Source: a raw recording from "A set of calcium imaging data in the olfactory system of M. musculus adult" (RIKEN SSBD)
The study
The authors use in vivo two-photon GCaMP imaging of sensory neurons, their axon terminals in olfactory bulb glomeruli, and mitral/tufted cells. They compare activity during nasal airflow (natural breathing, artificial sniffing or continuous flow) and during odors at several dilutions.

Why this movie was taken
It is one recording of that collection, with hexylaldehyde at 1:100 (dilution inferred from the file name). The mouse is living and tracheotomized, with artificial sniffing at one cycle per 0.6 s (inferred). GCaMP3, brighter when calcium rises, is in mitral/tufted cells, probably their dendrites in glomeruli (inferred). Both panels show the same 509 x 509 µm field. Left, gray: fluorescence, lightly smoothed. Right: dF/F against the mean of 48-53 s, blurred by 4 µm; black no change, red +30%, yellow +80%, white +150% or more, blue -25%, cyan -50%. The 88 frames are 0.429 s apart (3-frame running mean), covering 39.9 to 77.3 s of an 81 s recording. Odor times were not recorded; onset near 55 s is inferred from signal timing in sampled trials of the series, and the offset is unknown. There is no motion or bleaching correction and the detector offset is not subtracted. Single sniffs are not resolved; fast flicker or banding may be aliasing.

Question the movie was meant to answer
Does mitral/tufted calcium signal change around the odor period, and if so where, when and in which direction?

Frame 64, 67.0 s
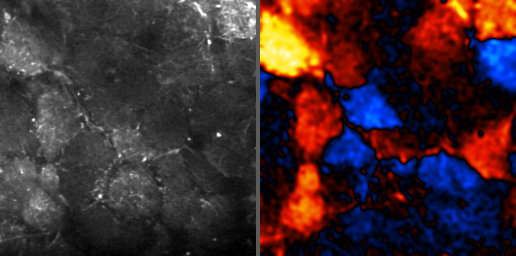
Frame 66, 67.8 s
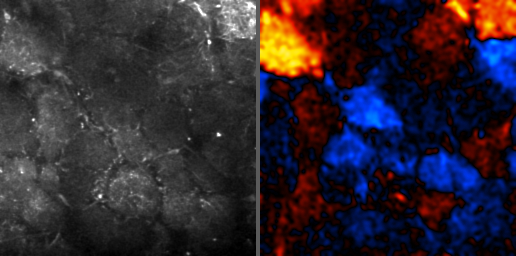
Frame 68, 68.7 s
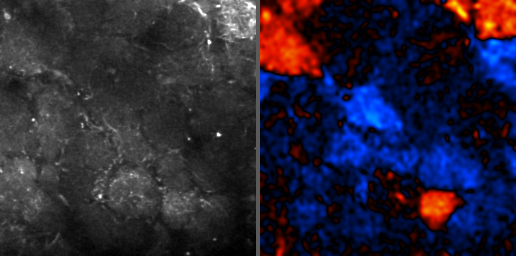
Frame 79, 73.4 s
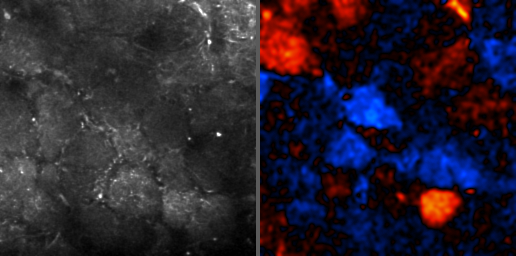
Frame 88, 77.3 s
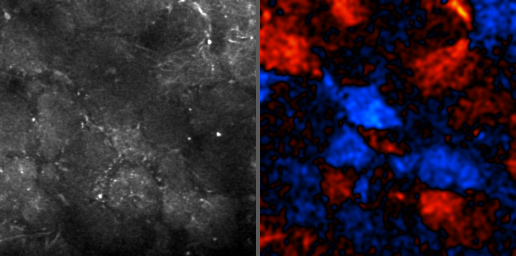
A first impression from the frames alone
A glomerulus nearly silent during the odor switches on when the others shut off and stays on for about 10 s. Seen: this domain stays near or a few percent below reference from 54.9 to 67.0 s, while its neighbours exceed 80%. It rises to about 10% at 67.8 s and 40-45% by 68.7 s, holds 45-50% past 73 s and is still 25-35% up at 77.3 s. Its border with the suppressed domain above stays sharp. The notes report the same timing in two repeat trials and a sniff-like 1.5 s beat during the after-phase. Inference: a brief rebound plus GCaMP3 decay is too short, so tufts are probably re-driven at each sniff. One speculative cause is hexylaldehyde inhibiting or antagonizing this receptor and then releasing it; others are lingering low-concentration odor or relief from local inhibition. The domain was hardly suppressed during odor, so simple post-inhibitory rebound fits poorly.

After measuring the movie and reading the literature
One glomerulus switches on when odor responses end
In three of three repeat trials in one mouse, a single olfactory bulb glomerulus stayed slightly below rest during a strong odor, then became about 60% brighter than rest just as its neighbours shut off and was still raised when the movie ended roughly 9 seconds later.

Three things could not be tested: blank air, a different dose or pulse length, and sensory input. There is also no stimulus trace. What follows shows an event; its cause is inference.

Most glomeruli here brighten when hexylaldehyde arrives near 55 s. One does the reverse. During the odor it sits 6-8% below rest. As the neighbours shut off near 67-68 s it rises to a mean of 61-65% above rest, and it is still about 42% up when the movie ends. This happens in 3 of 3 trials, all from one field in one mouse. Its half-rise at 68.1-68.2 s falls within the neighbours' half-falls at 67.3-68.3 s. Motion, saturation, repeated frames and temporal averaging cannot produce a step confined to one sharp domain.

The first reader saw the event correctly, underestimated its size, and missed the slight but consistent suppression. Suppression alone does not predict it: three other domains are suppressed more deeply in every trial, and none turns on. That weakens a general rebound or release from inhibition.

The after-phase is not indicator decay. It carries a 1.5 s beat, where a 0.6 s artificial sniff would alias. Its amplitude is 4-6% after the odor and below 0.3% during it; only 2 of 217 field tiles match it afterwards. Calcium is therefore probably renewed at each sniff. The pre-odor beat in this domain is weak and may leak from its neighbour, so the phase change of 133-156 degrees is suggestive only.

I modestly favour residual odor exciting a glomerulus that a strong dose suppresses. Two other domains that beat after the odor keep a phase nearer their odor phase than their pre-odor phase, while a recovering suppressed domain returns to its old phase. Against this, wash-in evoked at most 4-8% at the centre, most domains return to or below baseline, and the one strongly lingering domain hardly beats. Sensory-neuron inhibition then release, bulb disinhibition, and an unrecorded valve or contaminant stimulus remain open.

OFF responses are not new. OFF glomerular regions were 2% of 91 in one study, mitral OFF responses are known, and mouse mitral/tufted glomeruli form long-lasting inverted after-images (PMC13066794). What is left is one repeatable glomerulus with a sniff-modulated OFF response. The likely source paper could not be opened and may plot this trace. Varying pulse length and dilution, adding blank air, and imaging sensory terminals would decide.

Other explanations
1. Release from bulb inhibition unmasking ordinary airflow drive (0.25). For: suppressed during odor; step coincides with neighbours' shut-off. Against: 0 of 3 other suppressed domains turn on, including the directly adjacent upper domain; the target's phase differs from its weak pre-odor beat by 133-156 deg, though that beat may be bleed.

2. Sensory-neuron inhibition by hexylaldehyde, then release or rebound (0.20). For: PMC8059884 found suppressed M/T signals nearly always matched by suppressed glutamate; receptor specificity would explain one domain only. Against: terminals not imaged; large and long for a rebound.

3. Intrinsic rebound or self-sustained M/T bursting (0.05). Against: more than 9 s long, sniff-alias beat, other suppressed domains silent. The weak suppression also fits poorly.

4. A second stimulus at valve switching, such as a contaminant, pressure step or flow change (about 0.10). No blank trial excludes it. Only this domain steps up strongly, which a receptor-specific contaminant could also give.

5. Motion, focus, bleaching, display or processing artefact (under 0.01).

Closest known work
Nearest, opened: PMC13066794. Same: mouse M/T glomerular dendrites, distinct glomeruli active after odor end, ON and OFF patterns anticorrelated and long-lasting. Differs: GCaMP6f, other odors, 5 s pulses, population analysis; no sniff phase in the passages read; mechanism left open. What is left as new here: one glomerulus whose sustained OFF response carries a sniff-alias beat.

Others opened:
- PMC3578271: OFF juxtaglomerular cells that track offset when duration changes; 2% of 91 responding glomerular regions were OFF.
- PMC4219419: occasional mitral OFF responses; none in almost 1000 external tufted cell-odor pairs.
- PMC11908152: increase-then-decrease M/T glomeruli; no after-responses in the passages read.
- PMC8059884: M/T suppression mirrored by glutamate; some glutamate increases return slowly after offset.
- PMC6397952: M/T cells reporting concentration decrements.
- PMC7335155: antagonism in sensory neurons, for mixtures.
- PMC7378796, PMC13116878: sniff-locked and basal activity.
- PMC5890244, PMC4672005: nothing relevant in the passages read.

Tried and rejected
REJECTED
- Slow GCaMP3 decay: neighbours fall 10-90% in about a second.
- General rebound of suppressed glomeruli: 0 of 3 others turn on.
- Onset bump as clear low-concentration excitation: mostly edge bleed, with a 4-8% central remainder.
- A clear lag of the target behind the neighbours: half-times overlap.
- Saturation, repeated frames, motion.

CAN PROCESSING PRODUCE IT? The 3-frame mean blurs the step by about 0.4 s and cuts the beat to 0.19 of its size; it cannot create a 9 s rise. The dF/F panel was not used. The detector offset is not removed, which scales percentages but not sign or timing. The excerpt ends at 77.3 s, so the end of the response is not seen. The beat is aliased, so its absolute sniff phase is unknown, and scan row shifts phase between domains; only changes within a domain were compared.

WITHDRAWN from my first draft: that the beat occurs only in active domains. Suppressed domains beat at rest (about 2-3%), and the bright upper-left domain hardly beats. Also weakened: that the odor abolishes the target's own sniff beat, since 50 of 217 tiles beat as strongly before odor.

